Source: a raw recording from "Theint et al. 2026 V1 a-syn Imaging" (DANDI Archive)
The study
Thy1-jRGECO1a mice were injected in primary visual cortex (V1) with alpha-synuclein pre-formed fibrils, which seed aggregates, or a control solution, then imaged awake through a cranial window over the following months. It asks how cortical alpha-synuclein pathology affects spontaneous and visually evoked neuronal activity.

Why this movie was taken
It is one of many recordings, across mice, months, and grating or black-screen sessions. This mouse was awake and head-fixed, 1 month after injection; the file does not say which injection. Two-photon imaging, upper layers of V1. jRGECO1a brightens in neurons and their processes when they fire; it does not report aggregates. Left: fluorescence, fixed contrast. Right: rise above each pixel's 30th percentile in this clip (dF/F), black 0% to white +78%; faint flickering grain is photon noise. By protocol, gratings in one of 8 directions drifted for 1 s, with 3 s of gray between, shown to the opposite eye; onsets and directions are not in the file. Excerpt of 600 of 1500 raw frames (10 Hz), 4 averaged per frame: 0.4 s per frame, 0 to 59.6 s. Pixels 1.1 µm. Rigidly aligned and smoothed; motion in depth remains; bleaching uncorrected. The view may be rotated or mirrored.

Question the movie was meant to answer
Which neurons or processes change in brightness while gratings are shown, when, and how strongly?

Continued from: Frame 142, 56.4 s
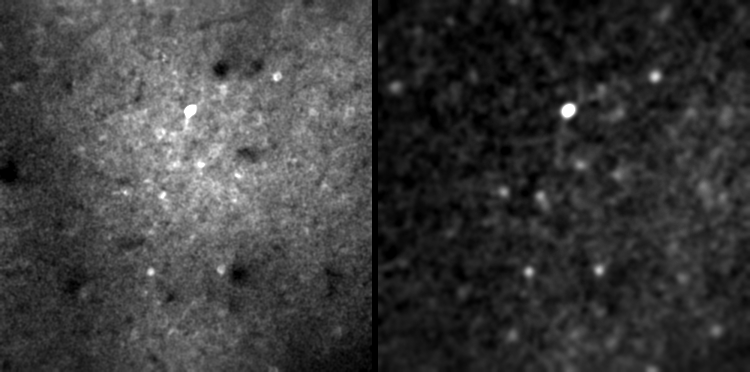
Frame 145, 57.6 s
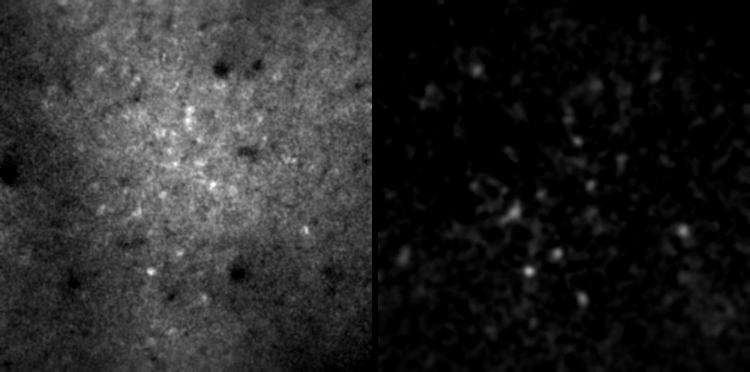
The upper-central neuron's long burst ends as activity passes to one of the broadest sets of neurons so far, and then most of the field falls quiet. Its soma is still at the top of the dF/F scale at 56.8 s, drops to about half by 57.2 s and is near baseline by 57.6 s. Most of that fall precedes the collapse of the diffuse signal, so spiking has probably stopped and calcium is being cleared.

Recruitment is staggered. The lower opposite-side neuron that was bright at 55.6 and 56.0 s returns at 56.8 s, so it probably fired again, and it fades only gradually. By 57.2 s a neuron about 27 µm from the central soma has strengthened into a bright rim, with an upper-left pair and a cell at the opposite edge. The neurons beside the upper and lower vessels fade meanwhile.

By 57.6 s diffuse signal falls field-wide and the bright rim keeps about a sixth of its rise. The fast decay of jRGECO1a in Thy1 lines (PMC6181368) can account for that in 0.4 s, although a slight depth shift cannot be excluded. The lower-left neuron, raised since about 54.4 s, stays bright, and a few lower cells are weakly visible, so the silence is not complete.

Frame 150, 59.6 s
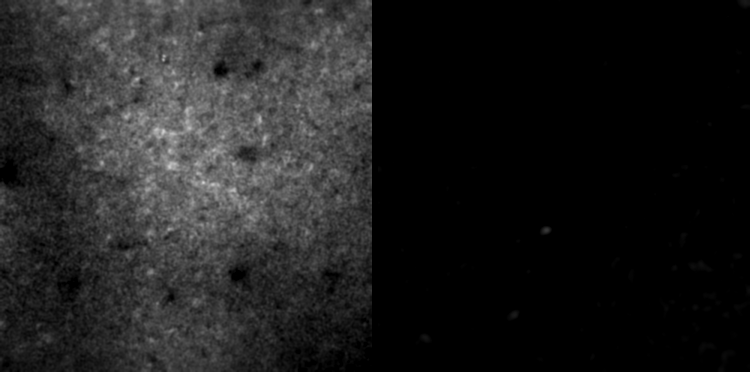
The network makes one last scattered recruitment, then falls into a lull. At 58.0 s the lower-left neuron brightens again rather than simply decaying, so it probably fired more spikes. Several central somata rise with it as diffuse signal increases, mainly on the opposite side. The lower opposite-side neuron fades despite that increase, which suggests calcium clearance.

By 58.4 s a different opposite-side neuron strengthens into a bright rim as the central group weakens. It is near baseline at 58.8 s with its rim still visible, so its fall is probably mostly calcium clearance. A soma near the lower edge is moderately raised at 59.2 s, almost alone, and nearly gone by 59.6 s.

Almost the whole field stays at or below baseline from 58.8 s onward while many rims remain visible. Spiking and neuropil activity are therefore probably low. The field is no dimmer than in the lulls at 19.2, 27.2 or 37.6 s, so bleaching need not be invoked, and this silence lasts three frames instead of one or two. Without grating onsets, it could be a gray interval or a spontaneous pause.

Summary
Spikes admit calcium into V1 neurons, mainly pyramidal cells, and calcium-bound jRGECO1a brightens until calcium is cleared. In Thy1-jRGECO1a mice the V1 signal halves in roughly 110 to 180 ms (PMC6181368), so bursts can appear and vanish between frames. Over about one minute, sparse, intermingled neurons fired in changing groups, usually for 0.4 to 0.8 s, between near-silent moments. Four cells recur. The upper-central neuron fired throughout and longest at 54.0 to 56.8 s. The left-central neuron fired at 3.6, 6.4, 12.0, 22.0 and 49.6 to 50.4 s. The outer-left neuron, about 60 µm away, fired at 13.6, 17.2 to 18.0, 27.6 to 28.4 and 31.2 s. The central soma fired at 9.6 s and repeatedly from 34.4 to 52.4 s. One of the broadest recruitments, at 56.8 to 57.2 s, preceded the final lull.

Diffuse signal rose and fell across the field, probably mostly neuropil. In other V1 recordings neuropil is coherent over at least 200 µm, and its signal spreads into vessel lumens at about 0.6 of its strength (PMC5519560), close to the two thirds seen here. Vessels and somatic rims held their places, so large depth movements are unlikely, though small ones remain possible. The lulls did not deepen with time, so bleaching is not evident. The unknown injection and unlabelled aggregates prevent any conclusion about pathology.

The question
The movie answers this partly. It shows which neurons brightened and when: the upper-central neuron (0.4, 2.8, 6.4 to 6.8, 12.4, 20.0 to 20.4, 23.6 to 24.4, 31.6 to 32.0 and 54.0 to 56.8 s), the left-central and outer-left neurons at the times above, the central soma (9.6, 34.4 to 34.8, 36.0, 38.0 to 39.6, 43.2 to 44.0 and 52.0 to 52.4 s), an upper neuron (33.6 and 36.8 s), and many weaker scattered cells. The strongest reached at least 78% dF/F, where the scale clips; before smoothing, the outer-left neuron reached at least about 110%. Most others stayed well below. The 43.2 to 43.6, 49.6 and 54.8 to 56.8 s frames give the best evidence for real firing, because somata stayed bright while diffuse signal fell or was low. The central soma's process became visible at its strongest peaks, as dendritic calcium would.

Somatic recruitment shows no 4 s rhythm here, and the diffuse signal only a weak one. Two other mice of the study viewing gratings show a strong 4 s rhythm in both. Grating-locked population drive therefore appears weak in this minute, but sparse, direction-tuned responses could escape such a test. Without onsets and directions, visual driving and tuning cannot be established.

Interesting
1. The central soma bursts repeatedly at irregular intervals, once for over a second (38.0 to 39.6 s), while close neighbours often stay near baseline. It could be highly excitable, strongly driven by arousal or broadly tuned. Confidence is high that it fires repeatedly, low about why. Align its activity to grating, running and pupil records, then compare black-screen sessions.

2. Diffuse signal rises or collapses almost field-wide within 0.4 s, sometimes opposite to somatic signals, as at 17.6 to 18.0 s. Shared axonal or dendritic input could fluctuate separately from local firing. In another mouse it follows the 4 s grating cycle, which supports a neural origin. Confidence is moderate; small depth movements or laser fluctuations could add to it. Fast volumetric imaging with a calcium-insensitive fluorophore would separate these.

3. The central soma and the upper neuron look filled during bursts and become rims around a dark nucleus at rest, without changing place. The indicator carries a nuclear export sequence, and nuclear filling was not seen in V1 (PMC4846379), so bright cytoplasm above and below the nucleus, plus display clipping, probably covers it. Confidence is high in the appearance, moderate in the cause. Higher-resolution z-stacks with a nuclear marker, during and between bursts, would test it.

